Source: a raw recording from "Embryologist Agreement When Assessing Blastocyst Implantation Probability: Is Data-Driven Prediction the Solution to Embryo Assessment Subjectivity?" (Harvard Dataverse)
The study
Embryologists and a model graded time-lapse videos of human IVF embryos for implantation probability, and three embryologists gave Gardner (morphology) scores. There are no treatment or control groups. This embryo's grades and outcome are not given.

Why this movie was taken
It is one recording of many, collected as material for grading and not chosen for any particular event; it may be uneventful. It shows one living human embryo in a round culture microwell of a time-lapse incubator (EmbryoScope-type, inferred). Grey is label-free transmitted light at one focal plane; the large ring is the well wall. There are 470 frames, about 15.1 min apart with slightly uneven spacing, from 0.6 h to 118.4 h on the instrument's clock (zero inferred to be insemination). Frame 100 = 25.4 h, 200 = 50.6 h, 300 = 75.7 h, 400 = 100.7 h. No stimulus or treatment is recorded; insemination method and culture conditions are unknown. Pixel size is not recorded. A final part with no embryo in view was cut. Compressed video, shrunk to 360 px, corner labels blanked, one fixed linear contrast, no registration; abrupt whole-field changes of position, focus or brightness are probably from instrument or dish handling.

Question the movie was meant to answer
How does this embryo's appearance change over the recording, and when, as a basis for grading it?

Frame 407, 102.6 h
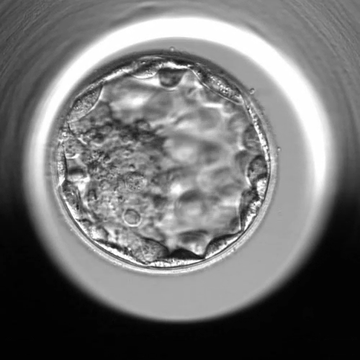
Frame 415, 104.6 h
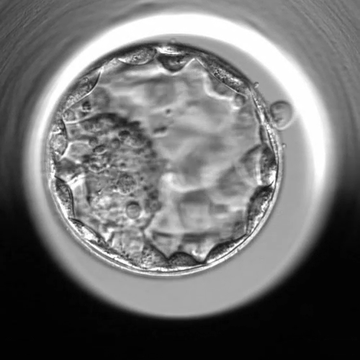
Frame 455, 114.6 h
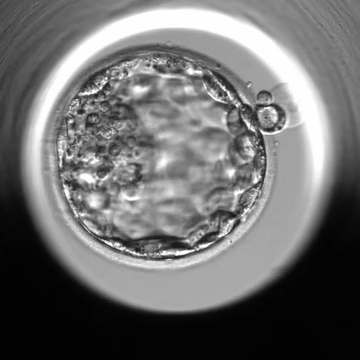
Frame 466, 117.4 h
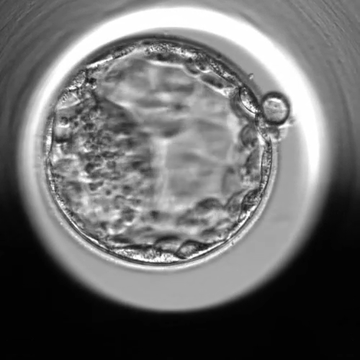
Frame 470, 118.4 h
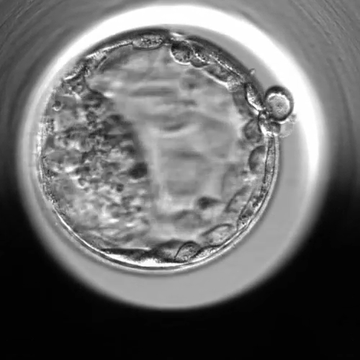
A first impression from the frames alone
External body and blebs grow before the largest collapse, suggesting a pressure-relief site. Seen: a body appears outside the zona at 103.3 h, enlarges in place, becomes sharply refractile by 109.6 h, and gains pale blebs from 110.6 h. The largest shrinkage follows by 114.1 h. At 114.6 to 114.9 h the refractile sphere, a smaller dark sphere and large pale blebs coexist; most pale blebs are lost by 115.6 h while the refractile body stays, and a new bleb grows during refilling. Inference: a trapped trophectoderm process may inflate with cavity pressure and leak or break when overloaded. The first collapse occurred before the body was visible, so this cannot explain every event.

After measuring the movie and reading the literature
Embryo squeezes cell material out before biggest shrinkage
One human blastocyst pushed a cell-sized blob out through its shell and the blob later grew pale bubbles, but the blob did not visibly deflate in the two clear shrinkages it was there for, so evidence that it relieves pressure is lacking.

What cannot be settled comes first. One focal plane every 15 minutes does not show whether the outside body is continuous with the epithelium, and I did not measure whether an openly connected hernia, such as that in FFDW_73, shrinks at a contraction. The argument below therefore lacks a positive control and concerns one embryo.

The description holds up. During fast expansion a round body appeared outside the zona at 103.1-103.4 h and was nearly full size by 105.8 h. A domed trophectoderm cell inside the shell at that spot flattened as the body grew, and granules then gathered at its zona side. Extrusion of epithelial material through a small gap is the natural reading, though stretching of the epithelium alone could flatten that cell. A dark rim from 109.8 h and pale blebs from 110.4 h resemble a stressed or dying cell; this is inference. The body also slid along the zona between 110.8 and 112.4 h, so it was loosely held by then.

The pressure-relief idea is partly right at most. In favour, the body grew during expansion and again, from 30 to about 34 px, during the last refilling, and blebs enlarged before the largest shrinkage. Against, its diameter stayed at 30 +/-1 px in 2 of 2 clear contractions: 4-7% at 106.8-108.4 h and the largest, begun by 113.8 h, with the outer zona down 8-9% and the epithelium 12-14% (hand-read). Large pale blebs were still there at 115.1 h and out of view at 115.4 h, whether burst or drifted. One of three contractions preceded the body, and FVHC_1454 contracted twice with none in view. At about 0.2% of the blastocyst volume, the body could not store what was lost. A leak through or beside it is not excluded.

Of three other movies, only FFDW_73 has an outside body, emerging from a slit cut into view between frames 270 and 280. Here no slit is seen. A cumulus-free oocyte at 0.6 h suggests ICSI, but no needle track was resolved.

The nearest paper opened, PMC5911372, describes a stalled extrusion through a ~5 um hole in mouse. PMC6993169 would call these shrinkages contractions and found no link between insemination method and collapse. What is left as new is one human example followed through contractions. The source paper could not be read. Focal stacks, a membrane dye, and several embryos with and without such bodies would test the rest.

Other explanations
1. Pressure-driven leak or relief at the site, about 20%. FOR: growth during expansion and refilling; blebs enlarge before the largest shrinkage; a leak beside the body is not excluded. AGAINST: body constant in 2 of 2 contractions; large pale blebs still in view over an hour after the onset at 113.8 h; 1 of 3 contractions preceded it; body-free FVHC_1454 contracts 2 of 2 times. As a storage valve it is too small (0.2% of volume).
2. TE breach at the hernia triggers only the largest event (overlaps 1), about 15%. FOR: coincidence, n = 1; TE rounded beside the site in frame 452. AGAINST: shrinkage had begun by 452, so rounding may be its result; TE rounds widely at 453-455.
3. Early ordinary hatching (overlaps the best explanation), about 30%. AGAINST so far: no cavity enters and no widening neck is seen in 15 h.
4. Trophectoderm projection (type named in a 1996 title cited by PMC6993169; that paper not opened), about 10%; membranes cannot be seen.
5. Passing debris or cumulus cell, under 5%: body grows at one site while the inner cell flattens. Its later sliding keeps this above zero.
6. Deliberate laser opening, about 5%: no slit like that in FFDW_73 is seen.

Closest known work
NEAREST: PMC5911372 (opened, passages): mouse parthenotes with a ~5 um drilled zona hole began hatching there with a small mass of cells, which stopped, and hatched elsewhere. SAME: limited, stalled extrusion through a small hole. DIFFERS: mouse, known hole, no contraction measurement in the passages read. Left as new: a human example with the body's size followed through contractions.
PMC6993169 (opened, passages): human EmbryoScope study; <50% volume loss is a 'contraction', which fits this embryo; considers the ICSI opening as an influence on collapse and finds no difference (51.6% IVF, 48.4% ICSI). No outside body in the passages read.
PMC5383253 (opened, passages): mouse '8'-shaped hatching in which the outside blastocyst portion collapses. DIFFERS: here the outside body holds no visible cavity and keeps its size.
PMC10310642 (opened, passages): arrested cells/debris expelled from human blastocysts but left inside the zona.
Abstracts only, not opened: PMC12401136 (polar body/needle geometry), PMC10543824, PMC7169924, PMC3606362 (laser holes, herniation).
Absence of a closer match rests on ten title/abstract searches of open papers.

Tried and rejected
Automatic zona circle fit: failed against the well wall. Automatic TE outline: usable to about frame 400. Edge tracking: good to frame 452, lost the edge at 453. Body circle fit: good for 410-431, then locks on inner rims; replaced by hand reading, which was not blinded. Averaged high-pass zona images for a needle track: nothing convincing. Last search refused. FFDW_73 hernia size against its cavity: not measured, so no positive control for coupling.
ARTEFACTS: no registration or averaging was used on the frames of the event, and every source frame is kept; the body is seen over 60 frames beside fixed zona debris, so projection, drift or excerpting did not create it. One focal plane can change apparent size and rim darkness, can hide blebs that drift out of focus (the small sphere defocuses at 458-459), and can misplace the site; 360-px shrinking and compression limit neck and track detection.

